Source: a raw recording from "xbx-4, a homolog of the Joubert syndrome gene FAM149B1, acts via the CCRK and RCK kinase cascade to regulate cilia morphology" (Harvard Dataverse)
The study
The authors study XBX-4, the worm homolog of the Joubert syndrome protein FAM149B1, in sensory cilia. They film GFP-tagged XBX-4 in live wild-type worms and dyf-18 mutants; DYF-18 is the worm CCRK kinase.

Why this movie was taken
It is one of many recordings collected to make kymographs and measure particle velocities in amphid, phasmid and AWA cilia. All recordings were deposited, whether or not used for kymographs, so movement should not be assumed. This one shows the head of a dyf-18 mutant at the amphid cilia. Grey is XBX-4::GFP, expressed from the xbx-4 promoter (promoter and tag order inferred from the file name); dendrites and tissue autofluorescence may also appear. Single plane, one channel, 512 x 512 px, 0.133 µm per pixel; 152 frames 0.301 s apart, 0 to 45.4 s. No stimulus is recorded; age, immobilisation and orientation are unknown. Frames are lightly smoothed at fixed contrast (gamma 0.5), so the brightest spots may clip; no bleach correction. The stack was probably motion-aligned, so shifting black edges and whole-image jumps or rotations can be artefacts.

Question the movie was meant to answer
Where is XBX-4::GFP in amphid cilia without normal DYF-18, and do any particles move along them, in which direction and how fast?

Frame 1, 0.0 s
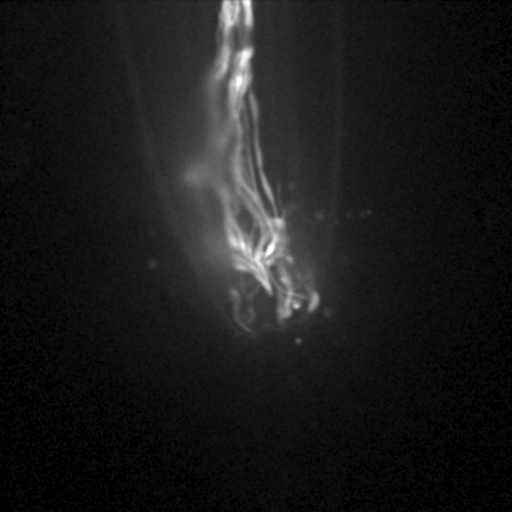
The system is the tip of a worm's head, where amphid sensory neurons send dendrites toward the nose, each ending in one or two cilia. Most amphid cilia lie bundled in a channel open to the outside, where they sample chemicals. In normal channel cilia, the motors kinesin-II and OSM-3 carry intraflagellar transport (IFT) trains outward and dynein returns them. In other work, CCRK-family kinases such as DYF-18 act with MAK-type kinases such as DYF-5 to limit cilium length and tune this transport. The experiment asks where XBX-4::GFP goes when DYF-18 is defective, and whether it moves as particles.

At this moment XBX-4::GFP fills much of the neurons: dendrites carry it as long parallel strands for nearly 30 µm, with a bright stretch that may be a swelling or overlapping dendrites. The strands then brighten and converge toward the nose over the last 6 to 10 µm, probably the ciliary bases and channel cilia entering the pore, so loss of DYF-18 function does not appear to exclude XBX-4 from cilia. Without a base marker, that boundary is a guess. Curled processes and puncta nearer the nose could be other sensory endings or misshapen cilia. One frame cannot reveal transport.

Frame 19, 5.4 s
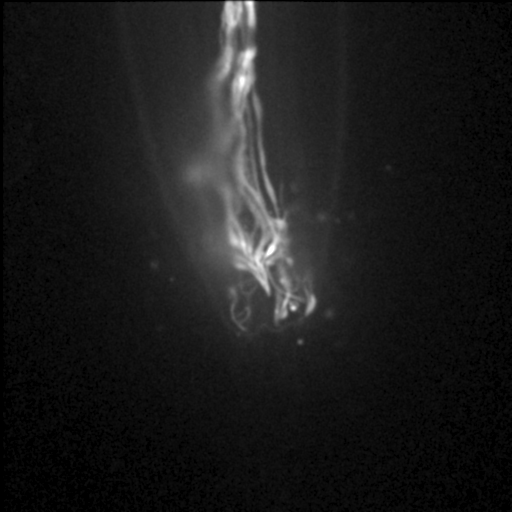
XBX-4::GFP holds a steady distribution over these 5 s while the worm's nose makes a small, slow swing. Measured against puncta fixed to the mount, the endings near the nose shift slightly toward the hooked process and then, between about 3 and 5.4 s, roughly 1 µm back to the other side; the presumed ciliary bases move half as much and the dendrites' bright stretch slightly the opposite way. Weak head-muscle activity probably causes this. The dendrites, their bright stretch and the brightest patches keep their spacing and relative brightness, so the patches look like standing pools at the presumed ciliary bases. A steady pool can still exchange molecules, so this does not rule out transport. IFT trains in normal worms travel roughly 0.5 to 1.2 µm/s and could cover several micrometres in this time, but no discrete particle can be followed along a cilium here, perhaps because bright overlapping strands hide weak ones.

Near the nose, a curled process becomes crisper, showing a thin loop with a side branch. Its slender ends carry XBX-4 too; the nose swing tilting it into focus explains this better than growth.

A few puncta outside the head keep their spacing, so they are probably stuck to the mount; another vanishes and a new one appears farther out, probably drifting particles and not ciliary cargo.

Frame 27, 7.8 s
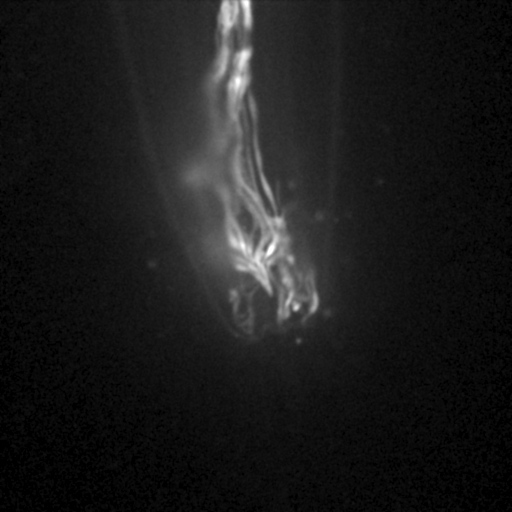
XBX-4::GFP keeps the same layout in the dendrites and presumed ciliary bases over these 2.4 s. The bright dendritic stretch and the two brightest pools where the strands converge keep their spacing, which fits a retained or slowly exchanging population. A train at normal IFT speed would advance roughly 1 to 3 µm in this time, yet no spot can be followed along a cilium, so velocity and direction remain unmeasured.

The endings nearest the nose look different: the thin loop blurs and loses its clear outline, while the process on the other side of the nose shows as a longer hook. The worm swings its nose about 0.6 µm toward the hook over this time, undoing the earlier swing, while the pools move only about 0.3 µm and the dendrites stay sharp. The same small bend probably tilts the nose tip through the focal plane. Ciliary growth or remodelling is not needed to explain it.

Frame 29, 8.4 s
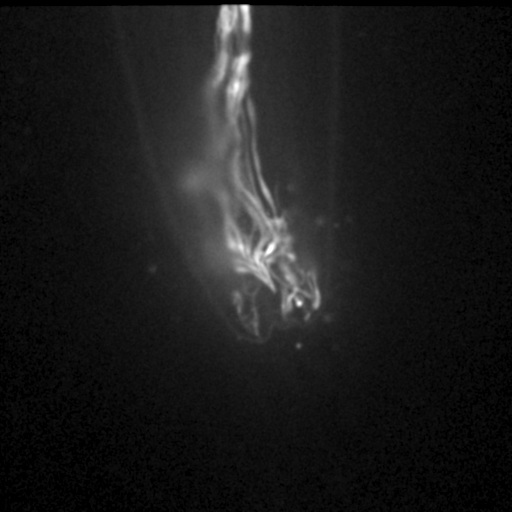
The worm is moving the tissue at its nose, so the ciliary endings shift without any visible transport inside them. The converging pools of XBX-4::GFP draw back about 0.7 µm toward the dendrites' bright stretch. That stretch keeps its spacing from the puncta outside the head, which argues that this is local shortening of the head tissue and not just image realignment. Head or nose muscles probably cause it, or a pharyngeal movement that pulls on the tissue.

The endings on both sides of the nose swing about 0.4 µm toward the hook, but the hook and its bright spot draw back more than 1 µm while the opposite process draws back only about half as far. That suggests a slight bend with the hook on its inner side.

This tissue motion, near 1 µm/s, overlaps normal IFT speeds and could be mistaken for transport. The bright spot sharpens but travels with its neighbouring processes, so it is not evidence of moving cargo. Within the cilia, XBX-4 shows no trackable particle.

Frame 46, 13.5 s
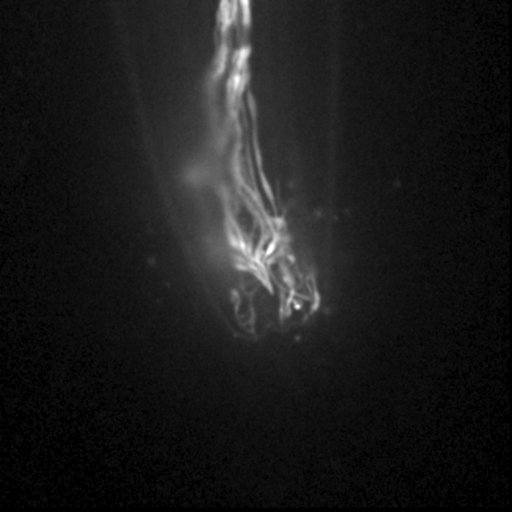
The head tissue lengthens again, undoing the earlier shortening. The converging XBX-4::GFP pools and the dendrites' bright stretch separate by about 0.8 to 0.9 µm, mostly between 11.1 and 12.9 s after little change before that. The bright stretch moves with the puncta outside the head, while the pools and endings advance relative to both; the image was probably aligned to the pools, which makes them look still. A reversible change that takes about three times as long to undo as it took to develop points to muscle relaxing after a contraction, or to a pharyngeal movement, not to growth of dendrites or cilia.

The opposite process opens into its thin loop again as its tip shifts, so tilt or focus probably changed with it.

XBX-4 keeps its distribution through this stretch, including the quiet seconds before it, and no particle can be followed along a cilium. At about 0.6 µm/s, the tissue movement would leave slanted kymograph traces resembling IFT, but shared by all neighbouring processes.

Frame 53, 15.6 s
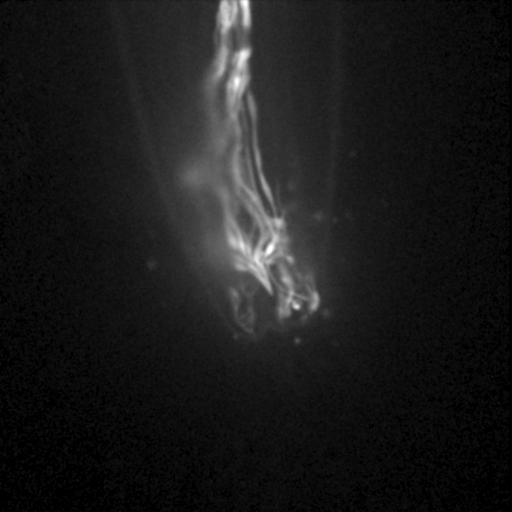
XBX-4::GFP holds its layout through this quieter interval. The pools at the presumed ciliary bases and the tapering bundle ahead of them, probably channel cilia gathering toward the pore, keep their shape and length. With little tissue movement, these 2.1 s give a cleaner test for transport than the contraction did: a train at normal IFT speed would advance about 1 to 2.5 µm, yet no spot can be followed along the bundle. XBX-4 may be mostly retained or exchanging diffusely here, but weak trains hidden by the crowded, bright strands remain possible, so this does not show that IFT has stopped.

The thin loop and the hook across the nose soften by the end while the dendrites stay sharp, so the nose tip probably tilted slightly out of focus again. The pools and the dendrites' bright stretch drift back together by about 0.2 to 0.3 µm relative to the mount, with their spacing almost unchanged, so the head slides slightly without contracting.

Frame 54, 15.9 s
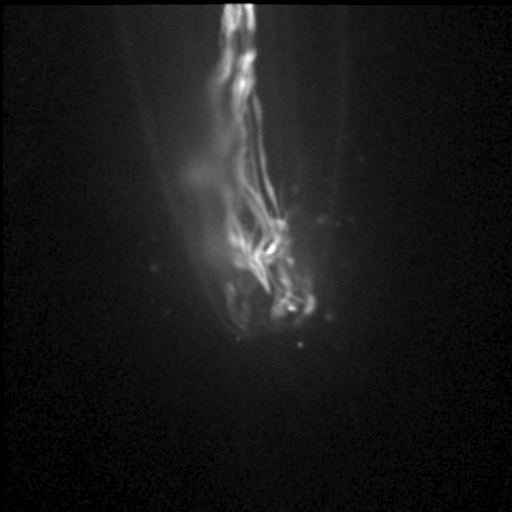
The worm swings its nose sideways in a single 0.3 s step, probably a small head-muscle bend such as a foraging twitch, and carries the cilia with it. Measured against the puncta outside the head, the hook, its bright spot and the opposite loop all shift about 1 µm the same way, away from the hook side. The tip of the converging bundle moves about 0.6 µm, the XBX-4::GFP pools only 0.3 µm, and the dendrites' bright stretch moves slightly the other way. This graded pattern fits a bend or pivot of about 3°. The pools also draw back about 0.4 µm, shortening the head ahead of the bright stretch by the same amount, and the opposite loop draws back about 1.1 µm against only 0.3 µm for the hook, as expected if the loop's side is inside the bend. The puncta do not rotate or follow the nose, so they are more likely stuck to the mount than to the cuticle.

The endings move at about 3 µm/s, faster than normal IFT, and neighbouring processes share the motion, so it is not cargo transport. XBX-4 keeps its distribution. An IFT train would advance only 0.15 to 0.4 µm here, so this step cannot test transport.

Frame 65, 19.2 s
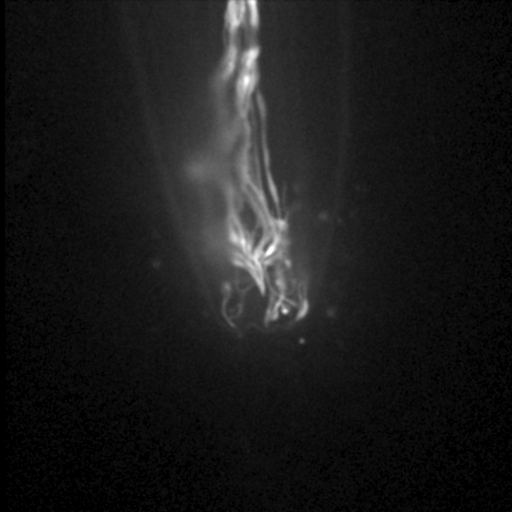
The worm bends its nose further away from the hook side, holds it, eases back briefly and then bends again, so the step at 15.9 s was the start of a larger movement. Measured against the puncta on the mount, the hook and its bright spot shift another 0.8 µm away by 16.5 s, stay nearly steady through 18.0 s, swing back about 0.8 µm by 18.6 s, and by 19.2 s lie about 1.1 µm away again, at their most bent so far. The XBX-4::GFP pools follow sideways only about a quarter as far in that last swing. Head-muscle contraction, as in foraging, probably drives this. The pools also draw back another 0.4 µm by 16.5 s and advance again by 18.6 s, so the head finishes about 0.5 µm longer between them and the dendrites' bright stretch.

The opposite loop regains its crisp outline in the most bent posture, supporting tilt through focus over ciliary remodelling.

XBX-4 keeps its pools and tapering bundle. IFT trains could cover roughly 1.6 to 4 µm over this interval, yet no spot can be followed along a cilium; the hook's bright spot moves with its neighbours.

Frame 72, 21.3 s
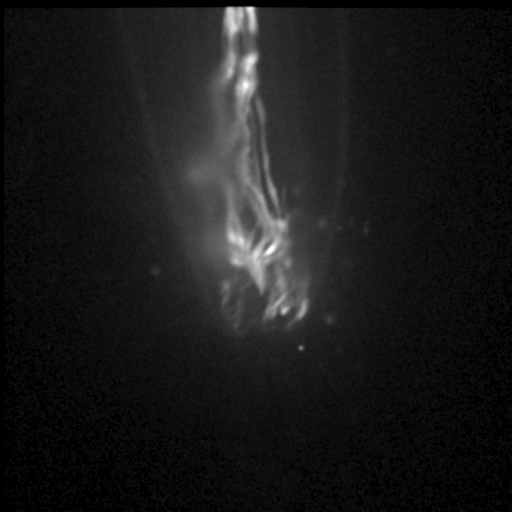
The worm pulls its nose back in another quick shortening, like the one at 8.4 s but faster. The nose stays bent and nearly still until 20.7 s; then, in about 0.6 s, the XBX-4::GFP pools and the endings draw back roughly 1.1 µm relative to the puncta on the mount. The dendrites' bright stretch retreats only about 0.3 µm, so the head between it and the pools shortens by about 0.8 µm. Head-muscle contraction or a pharyngeal pull remains the likely cause, here with little sideways bending of the endings.

The endings smear, the opposite loop loses its outline and the bundle's separate strands merge, while the brightest mount punctum stays round. The tissue therefore probably moved during the exposure or tilted out of focus; cilia need not have changed shape.

XBX-4 keeps its distribution. During the quiet 1.5 s, a normal IFT train would cover about 0.75 to 1.8 µm, yet no spot can be followed along a cilium. The later retraction, near 2 µm/s, is shared by pools and endings and could mimic retrograde transport.

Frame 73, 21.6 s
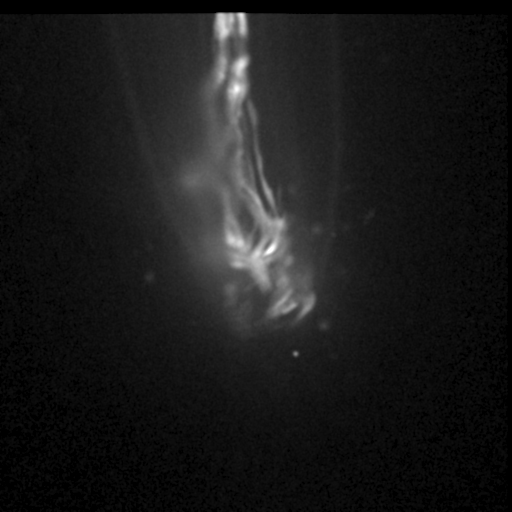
The worm continues the retraction and now bends its nose toward the hook side, probably by asymmetric head-muscle contraction. Measured against the mount puncta, the XBX-4::GFP pools draw back another 0.9 µm and the dendrites' bright stretch about 0.35 µm, so the head between them shortens slightly more. The pools also swing about 0.8 µm toward the hook side, while the bright stretch shifts about 0.4 µm the other way, a tilt of roughly 3° opposite in direction to the swing at 15.9 s. The hook moves farthest, about 1.5 µm backward and nearly 2 µm sideways. The opposite process swings sideways too but retreats much less, as expected if the hook side is the inside of the bend.

The hook's bright spot smears into a streak and the opposite loop fades, probably through motion or loss of focus, so this is not evidence that cargo left. XBX-4 keeps its pools. At several µm/s, the endings' shared movement is too fast for IFT, and this step cannot test transport.

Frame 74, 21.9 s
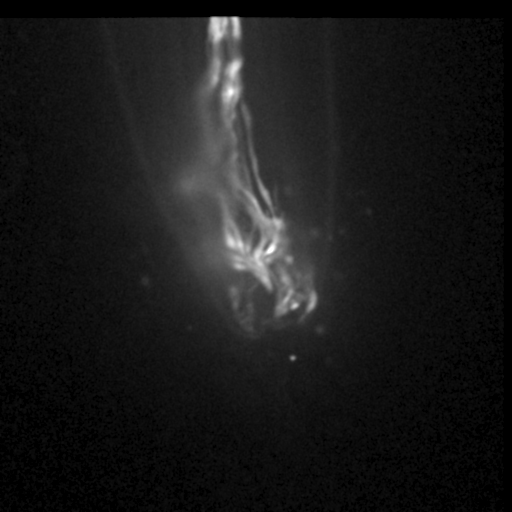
The worm keeps bending its nose toward the hook side and drawing it back, but more slowly, as if the muscle contraction is nearing its peak. Measured against the mount puncta, the XBX-4::GFP pools move about 0.3 µm sideways and 0.4 µm backward, less than in the step before. The dendrites' bright stretch shifts roughly 0.4 µm the other way and retreats only about 0.1 µm. The distance between them barely changes, so the head has almost stopped shortening while it tilts another 2°.

The endings sharpen: the hook's bright spot is compact again, and paired strands of the opposite process reappear. This supports the earlier view that motion or focus, and not loss of cargo, blurred them. Slower tissue motion probably helps, although tilt may also have brought the endings back into focus.

XBX-4 keeps its pools and tapering bundle. The shared shift, roughly 1.5 µm/s at the pools and more at the endings, is tissue movement, and an IFT train's 0.15 to 0.4 µm advance could not be separated from it.

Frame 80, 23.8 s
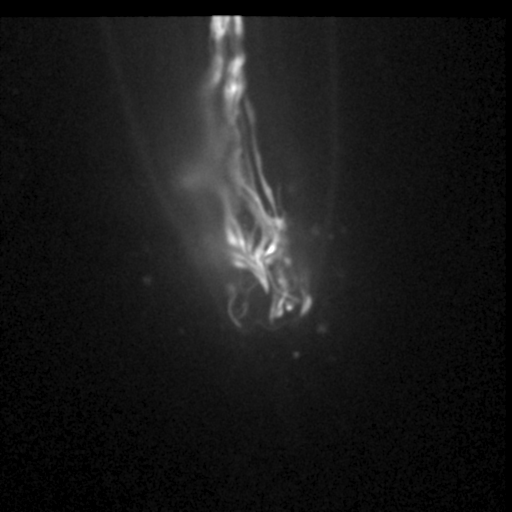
The worm deepens the bend a little until about 22.6 s and then releases it, as expected if a head-muscle contraction peaks and relaxes. The endings shift a further 0.4 µm toward the hook side by 22.3 s, are nearly still until 22.9 s, and start back by 23.2 s. By 23.8 s, measured against the mount puncta, the hook and its bright spot have swung about 1.2 µm back toward the midline and the XBX-4::GFP pools about 0.3 µm, while the dendrites' bright stretch shifts about 0.4 µm the opposite way and retreats about 0.3 µm. The pools also advance 0.2 to 0.3 µm, so the head lengthens by about 0.4 µm; much of the earlier retraction remains.

The opposite process regains its crisp loop, as it did in the previous bend away from the hook side. The hook's bright spot dims, but so does the brightest mount punctum, so part of this change is probably a focus shift and not cargo loss.

XBX-4 keeps its pools and tapering bundle. The still moment is too short for a useful test: a normal IFT train would cover only about 0.3 to 0.7 µm, and no spot can be followed along a cilium.

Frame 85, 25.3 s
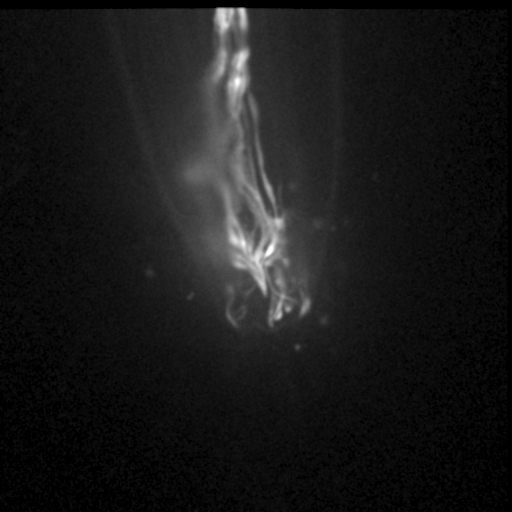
The worm keeps relaxing out of the retraction, so its head lengthens again. Measured against the mount puncta, the XBX-4::GFP pools advance about 1.1 µm toward the nose over these 1.5 s, while the dendrites' bright stretch follows by only about 0.2 µm, so the head between them lengthens by roughly 0.8 µm. The hook and opposite process advance about as far as the pools and, like them, swing about 0.4 to 0.5 µm further back toward the midline. Unlike the abrupt pull, this recovery is spread over several frames, as expected from gradual muscle relaxation and elastic recoil.

The mean speed, about 0.8 µm/s, falls within the normal anterograde IFT range, but pools and endings share it, so it is tissue motion. Within the converging bundle, no spot advances relative to its neighbours, and XBX-4 keeps its distribution. The hook's bright spot dims by about a third while a spot on the neighbouring process stands out more, probably from tilt through focus and not from cargo passing between them. A new spot beside the nose appears within one frame and is probably a drifting particle.

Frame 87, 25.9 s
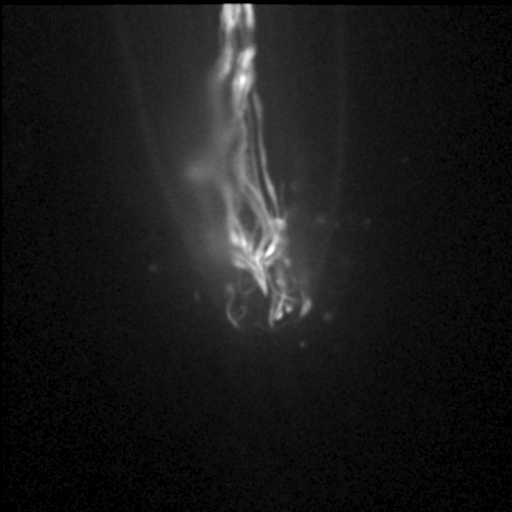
The worm keeps relaxing out of its retraction while its nose bends further away from the hook side. Measured against the mount puncta, the XBX-4::GFP pools advance about 0.6 µm and swing about 0.4 µm away from the hook side. The dendrites' bright stretch advances about 0.3 µm and shifts slightly the other way, so the head between them lengthens by only 0.1 to 0.3 µm and tilts by roughly 2°, passing its posture at the start of the recording. Most of the recovery is now the whole head sliding forward. The change is spread across both frame steps. Gradual relaxation of head muscle, perhaps aided by elastic recoil of the cuticle, could explain both movements.

The hook and loop advance about as far as the pools and keep their shapes, so the motion, near 1 µm/s, is again shared tissue movement, despite matching normal IFT speeds. XBX-4 keeps its distribution, and no spot advances within the bundle; a train's 0.3 to 0.7 µm would be hard to separate here. Two faint spots beyond the head move independently of the puncta, so they are probably drifting particles.

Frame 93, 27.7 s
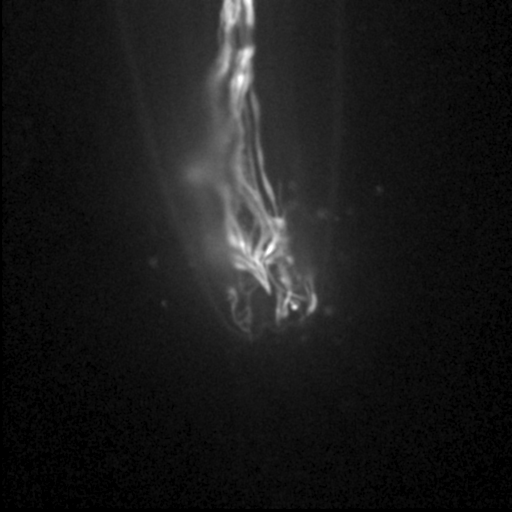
The worm completes its forward recovery and swings its nose back toward the hook side, so the bend at 25.9 s did not last. Measured against the mount puncta, the XBX-4::GFP pools advance gradually by about 0.6 µm and the dendrites' bright stretch by about 0.7 µm. This is therefore forward movement of the whole head, without lengthening.

The swing shows ahead of the pools: the nose goes slightly further from the hook side until 26.2 s, then the hook ends about 0.7 µm and the bundle's tip about 0.3 µm toward the hook side. The opposite process advances about 1 µm, twice as far as the hook, again placing the hook side inside the bend. Uneven head-muscle contraction is the likely cause. Around 27.1 s the opposite loop becomes a fainter, doubled outline and the hook's bright spot sharpens, probably as the nose tilts through focus.

XBX-4 keeps its distribution. A normal IFT train could cover about 0.9 to 2.2 µm here, yet no spot advances along the bundle relative to its neighbours.

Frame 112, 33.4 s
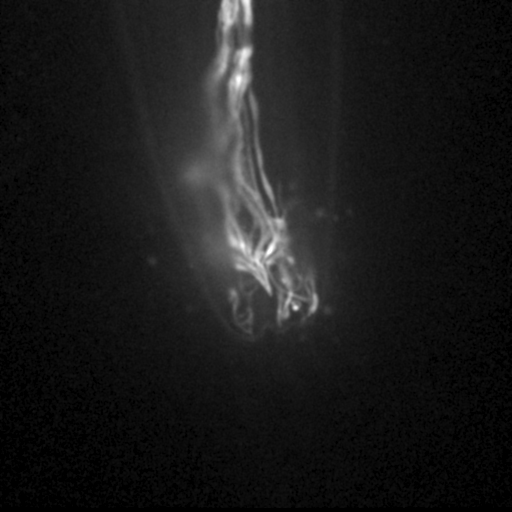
The worm settles close to the posture it had at the start and holds it for almost 6 s, probably through steady head-muscle tone or simply because it has come to rest in the mount. The XBX-4::GFP pools, dendritic bright stretch, hook and loop shift by about 0.1 to 0.4 µm relative to the mount puncta, nearly all of it before 30 s, giving the longest quiet window so far.

A normal IFT train would cover roughly 3 to 7 µm in this time, much or all of the bundle's length, yet no spot can be followed along it. The pools and the hook's compact spot keep their places and nearly the same brightness, which strengthens the case for a retained or balanced population of XBX-4. It still cannot exclude rapid exchange or weak trains hidden among crowded strands, and without matched wild-type data, the lack of visible movement cannot be attributed to losing DYF-18.

The only clearly travelling spots lie outside the head, where they wander, change shape and disappear: probably floating debris or bacteria.

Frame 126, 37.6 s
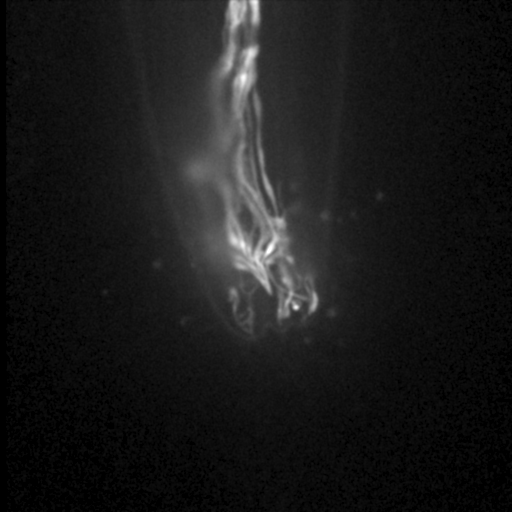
The worm keeps its resting posture until about 36.4 s, then its nose swings slightly away from the hook side by 37.3 s and stays there. Measured against the mount puncta, the XBX-4::GFP pools, hook and opposite loop swing about 0.6 to 0.7 µm and draw back about 0.5 µm. The dendrites' bright stretch retreats by the same amount, with little sideways shift, so the whole head slides back and its front tilts by roughly 2° without clearly changing length. Muscle relaxing on one side or contracting on the other would look the same. The endings keep their shapes and brightness, so this movement stays largely within the focal plane.

The quiet window before it spans over 8 s, in which a normal IFT train would cover about 4 to 10 µm. No spot advances along the bundle, and the pools hold their places. From about 30 s on, the tissue is still to within a few hundredths of a micrometre, and a single compact train brighter than roughly 6% of the bundle's own signal should have stood out. This supports a retained or steadily exchanging population of XBX-4, but weaker or overlapping trains could still be hidden.

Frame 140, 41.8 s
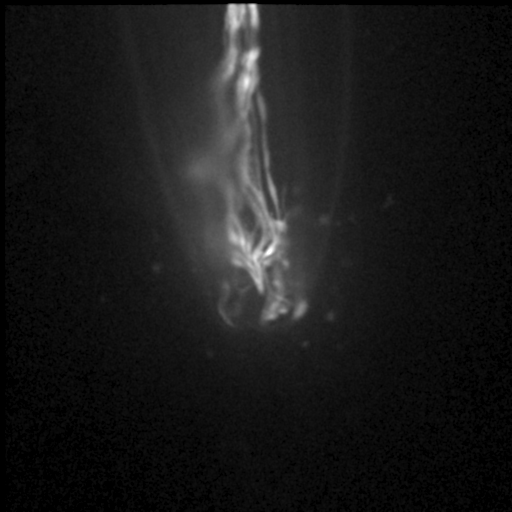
The worm holds its posture until about 39.4 s, lets its nose drift slowly back toward the hook side, and then bends it sharply the other way between 41.2 and 41.8 s. The drift carries pools and endings together by about 0.5 µm from 39.7 to 41.2 s. In the sharp bend, measured against the mount puncta, the hook and opposite process shift sideways by about 2 µm, the bundle's tip by about 1.2 µm and the XBX-4::GFP pools by about 0.4 µm. The dendrites' bright stretch shifts about 0.6 µm the other way, and its distance to the pools shortens by little more than 0.1 µm. This suggests a bend centred just behind the pools, probably as muscle on the side away from the hook contracts.

The hook's bright spot dims and merges with neighbouring processes, and the opposite loop collapses to a single arc. Because both sides change with the twitch, tilt, defocus or motion blur explains this better than cargo loss.

During the quieter phase a normal IFT train would cover about 1.8 to 4.3 µm, yet no spot advances along the bundle. The final shared shift, near 3 µm/s or faster, is tissue movement.

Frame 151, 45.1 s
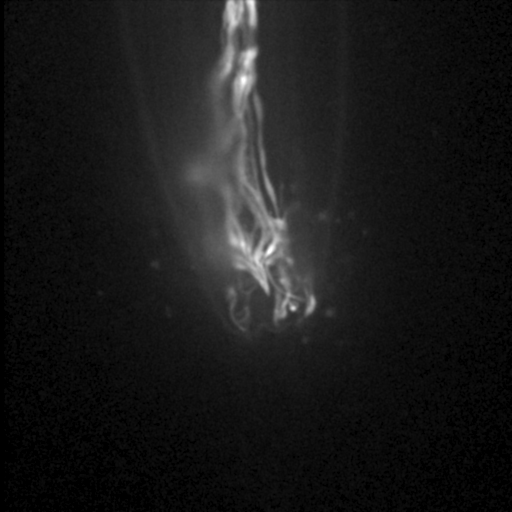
The worm bends its nose further away from the hook side, holds it there, then relaxes and swings back, probably as head muscle contracts and releases. Measured against the mount puncta, the endings swing about another 1 µm by 42.4 s, the XBX-4::GFP pools draw back roughly 0.4 µm by about 43.0 s, and the tissue stays nearly steady until about 43.6 s. By 45.1 s, the hook's bright spot lies about 1.6 µm back toward the hook side from its position at 41.8 s, and the bundle's tip about 0.8 µm, while the pools shift sideways only about 0.25 µm and advance again.

During the hold, the hook, its bright spot and the opposite loop nearly vanish, yet a compact spot on the neighbouring process becomes brighter, and the dendrites and pools stay sharp. Both endings reappear on the return, with the bright spot compact again, so tilt through focus explains the fading and cargo loss does not.

A normal IFT train could cover about 1.7 to 4 µm here, yet no spot advances along the bundle. With the recording nearly over, XBX-4 remains in dendrites, pools and slender endings, its transport unmeasured and not ruled out.

